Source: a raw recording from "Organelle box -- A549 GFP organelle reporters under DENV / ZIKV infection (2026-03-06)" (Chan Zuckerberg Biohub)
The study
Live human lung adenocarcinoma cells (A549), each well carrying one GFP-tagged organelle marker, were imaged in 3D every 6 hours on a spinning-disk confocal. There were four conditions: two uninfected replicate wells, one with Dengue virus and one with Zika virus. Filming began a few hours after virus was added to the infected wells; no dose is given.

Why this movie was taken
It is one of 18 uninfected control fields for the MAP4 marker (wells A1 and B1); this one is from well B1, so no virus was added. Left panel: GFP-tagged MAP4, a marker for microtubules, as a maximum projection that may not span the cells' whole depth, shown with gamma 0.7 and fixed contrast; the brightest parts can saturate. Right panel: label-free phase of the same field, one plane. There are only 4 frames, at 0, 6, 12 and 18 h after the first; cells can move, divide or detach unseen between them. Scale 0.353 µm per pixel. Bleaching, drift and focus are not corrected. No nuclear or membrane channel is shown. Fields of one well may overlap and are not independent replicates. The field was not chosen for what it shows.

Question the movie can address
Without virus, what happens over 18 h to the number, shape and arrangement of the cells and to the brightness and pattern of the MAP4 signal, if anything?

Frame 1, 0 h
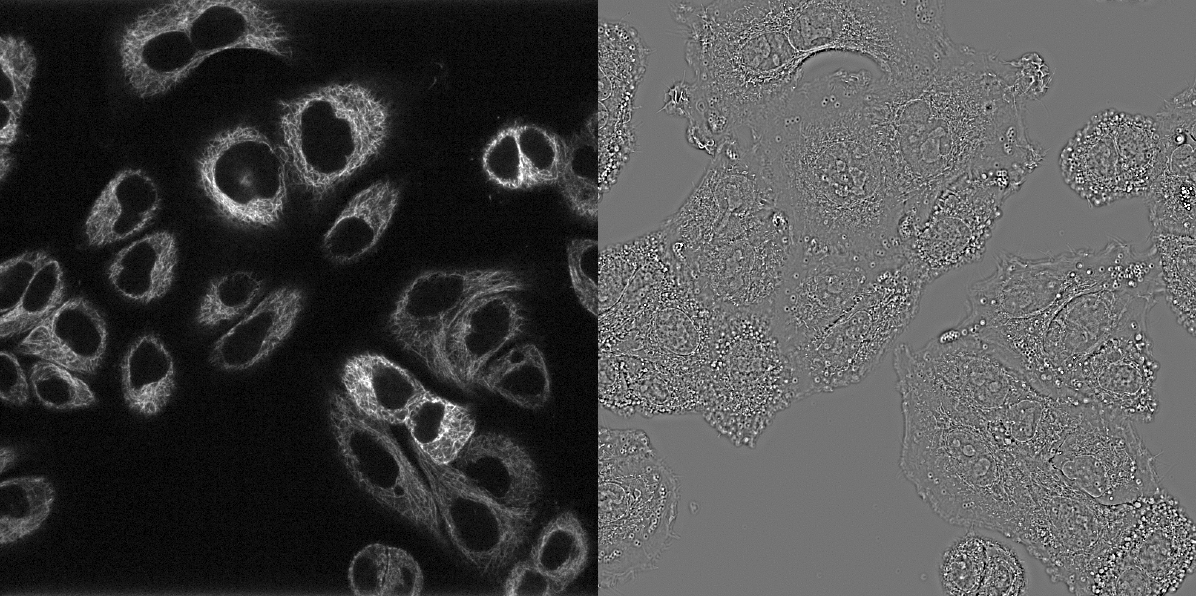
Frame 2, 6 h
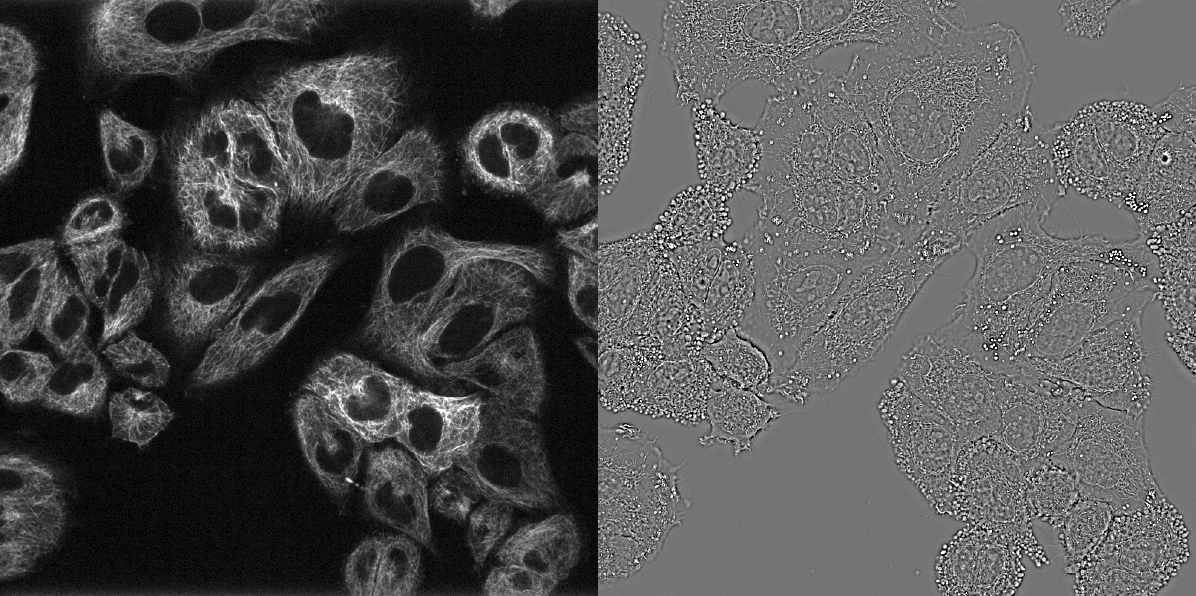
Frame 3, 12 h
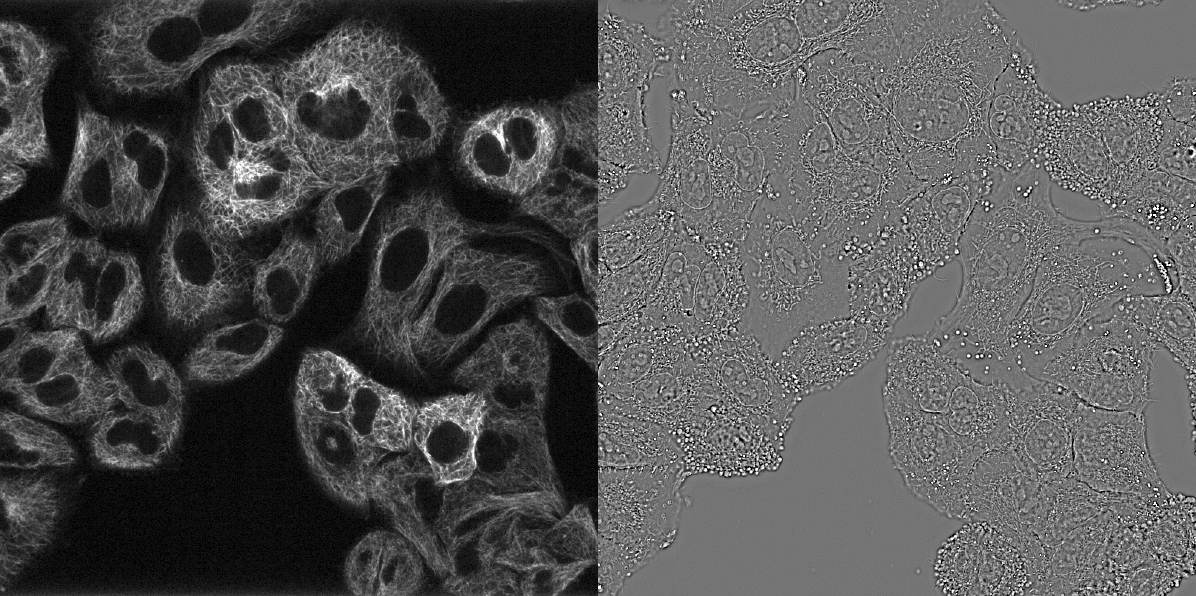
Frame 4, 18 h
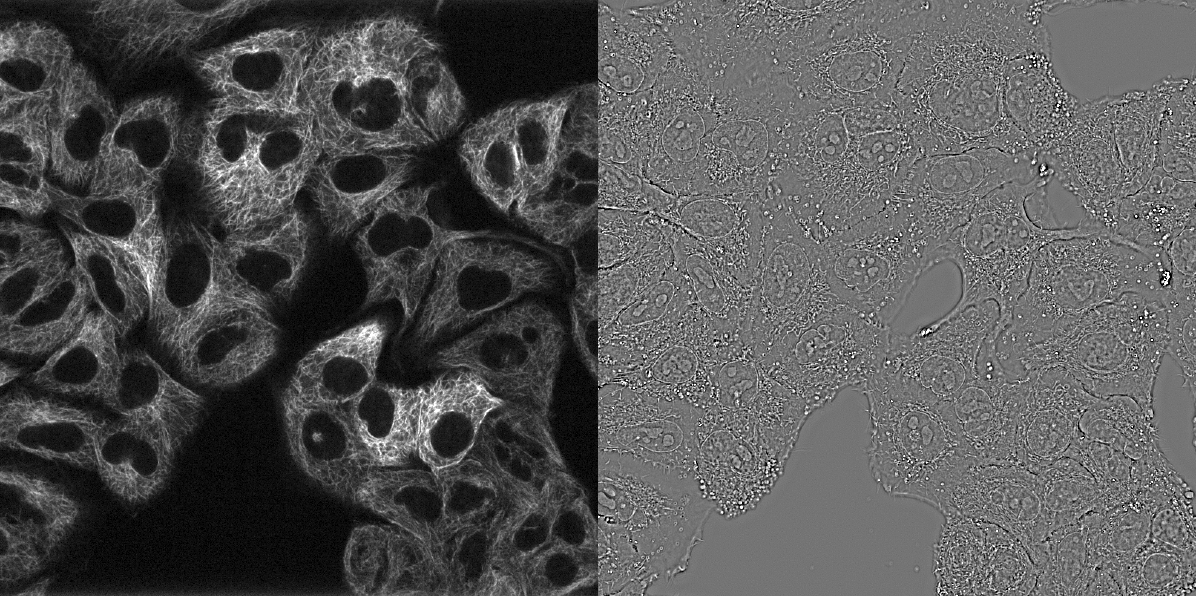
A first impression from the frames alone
One cell goes from one nucleus to about four compartments, and its place later holds a mononucleate-looking cell beside a binucleate-looking cell. Seen: one round nucleus at 0 h, several MAP4-free compartments crossed by thick MAP4 bundles at 6 h, about four still at 12 h. At 18 h a one-nucleus cell lies directly above a cell with two clear nuclei, and phase suggests a third outline there. Inference: an abnormal or multipolar mitosis with failed cytokinesis, followed hours later by partial partition of a multinucleate cell. Stacked daughters that slid apart would look similar. Partition long after nuclei re-form would be unusual, so the order of events matters.

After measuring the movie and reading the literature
One giant-nucleus cell becomes four nuclei within 6 h
In one uninfected lung cancer cell culture, a cell with one very large nucleus is replaced within six hours by a tight group of four smaller nuclei; by 12 h at least one of these lies behind what looks like a cell border, so the apparent late splitting is best read as daughters of an abnormal division sliding apart, though the division itself was not filmed.

Nothing in this movie shows the division itself. There is no DNA or membrane channel, no z-stack here, and six hours pass between frames, so mitosis and cytokinesis are inferred, from one group of cells.

What is seen is solid. At 0 h the cell beside the lobed giant has a single nearly round nucleus of about 370-385 µm², among the largest in the field. At 6 h four nuclei of 100-151 µm² lie in a 2x2 block in its place, in phase as well as in MAP4, so the projection did not create them. Every immediate neighbour at 0 h has a counterpart at 6 h, so no visible cell is missing that could have moved in (by eye). At 12 h there are three clear nuclei and a small fourth; at 18 h a one-nucleus cell lies above two clear nuclei and a dim third area that I cannot identify.

The supposed late partition is not supported. At 12 h a dark phase line in a MAP4 dip separates the upper-right nucleus from the left one. An unbiased scan places the two darkest spots of the group on it, at the level of clear cell pairs elsewhere and below nearly all of the inside of a one-nucleus giant cell. The nucleus behind it resembles that of the 18 h upper cell. So the cell was probably separate by 12 h and slid away. At 6 h the evidence is mixed: bundles follow a similar course, but lines traced on them are unexceptional, and the one scan candidate is no darker than control lines. Partition between 6 and 12 h is therefore not excluded.

Two normal cycles do not fit into six hours (established knowledge), and the 6 h nuclear sizes fit a four-way split better than a two-way one, although the small 36 µm² nucleus at 12 h speaks against equal shares. I favour multipolar or otherwise abnormal mitosis of a probably polyploid cell with incomplete cytokinesis, about 70%. A hidden or incoming cell is the main rival, about 15%.

Bundle-lined compact groups are ordinary here: 2 of 5 other movies have similar ones, and in one a cell slides out. None of the 5 showed the one-to-four step by eye.

The record has no paper. Multipolar mitosis with failed cytokinesis is described in drug-treated lung cancer lines including A549, spontaneously in MCF10A, and four nuclei from one multipolar division in HEK293. This adds one incompletely observed, untreated A549 example. The archive's 3D stack at 6 h could settle which nuclei share a cytoplasm.

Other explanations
1. Bipolar division plus a hidden or incoming cell or cells: about 15%. For: cells here shift about 50 px in 6 h and overlap; a small cell appears to the left at 6 h. Against: compact block of small nuclei, all visible neighbours accounted for.
2. The 0 h cell already held several overlapping nuclei or lobes: about 10%. For: notched outline, MAP4 focus over it, poorer phase at 0 h. Against: smooth single outline, no internal line.
3. Fragmentation or slippage in one cell, then partition without mitosis: about 5%. For: no firm border at 6 h. Against: border by 12 h.
4. Artefact: below 2% for the four outlines at 6 h, since single-plane phase shows them independently of the MAP4 projection. Projection can, however, make separate overlapping cells look like one shared cytoplasm at 6 h, and this is the likely source of the 'late partition' impression.

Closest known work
Nearest: PMC12128980 (opened, passages): lung cancer lines including A549, live imaging with vehicle controls; multipolar mitosis followed by cytokinesis failure and fusion of progeny. Same: cell type and outcome class. Differs: CDK2 inhibition, FUCCI. Left as new: only one untreated MAP4-marked example.
PMC13325660 (opened, passages): spontaneous multipolar mitosis at about 1-2% in MCF10A, mostly tripolar, with polyploid progeny through cytokinesis failure. Differs: cell line.
PMC2289843 (opened, passages): H2B-GFP films of HEK293; a tripolar metaphase giving four nuclei and a tetrapolar one giving three. Differs: line, chromosome focus.
PMC6721694 (opened, passages): multipolar division of heat-induced polyploid cells; cites 97% of binuclear HeLa cells forming tri- or tetrapolar spindles.
PMC6199859 (opened, passages): staurosporine-induced polyploid giant A549 cells.
PMC9957731 (abstract only): multipolar endomitosis in giant cells of an ovarian carcinoma model.

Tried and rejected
Threshold segmentation leaked for the mother nucleus; hand outlines and hole segmentation replaced it. A bright 6 h dot, about 1 µm, looked like a midbody, but its contrast (0.55) equals ordinary texture spots while an obvious bridge in the same frame scores 0.75; not used. A first MAP4 comparison of the upper-right part included its nucleus; cytoplasmic patches gave 0.18-0.20 against 0.24-0.32, only suggestive. A check line on the group/giant border at 12 h was not sharp (minimum 104), so a missed line does not prove a shared cytoplasm. Two dark lines near the 6 h bundles sit about 5 px off them and may be nuclear edges. One scan line near the rim of the 6 h negative-control box reached 72.6; it was not traced to a structure.

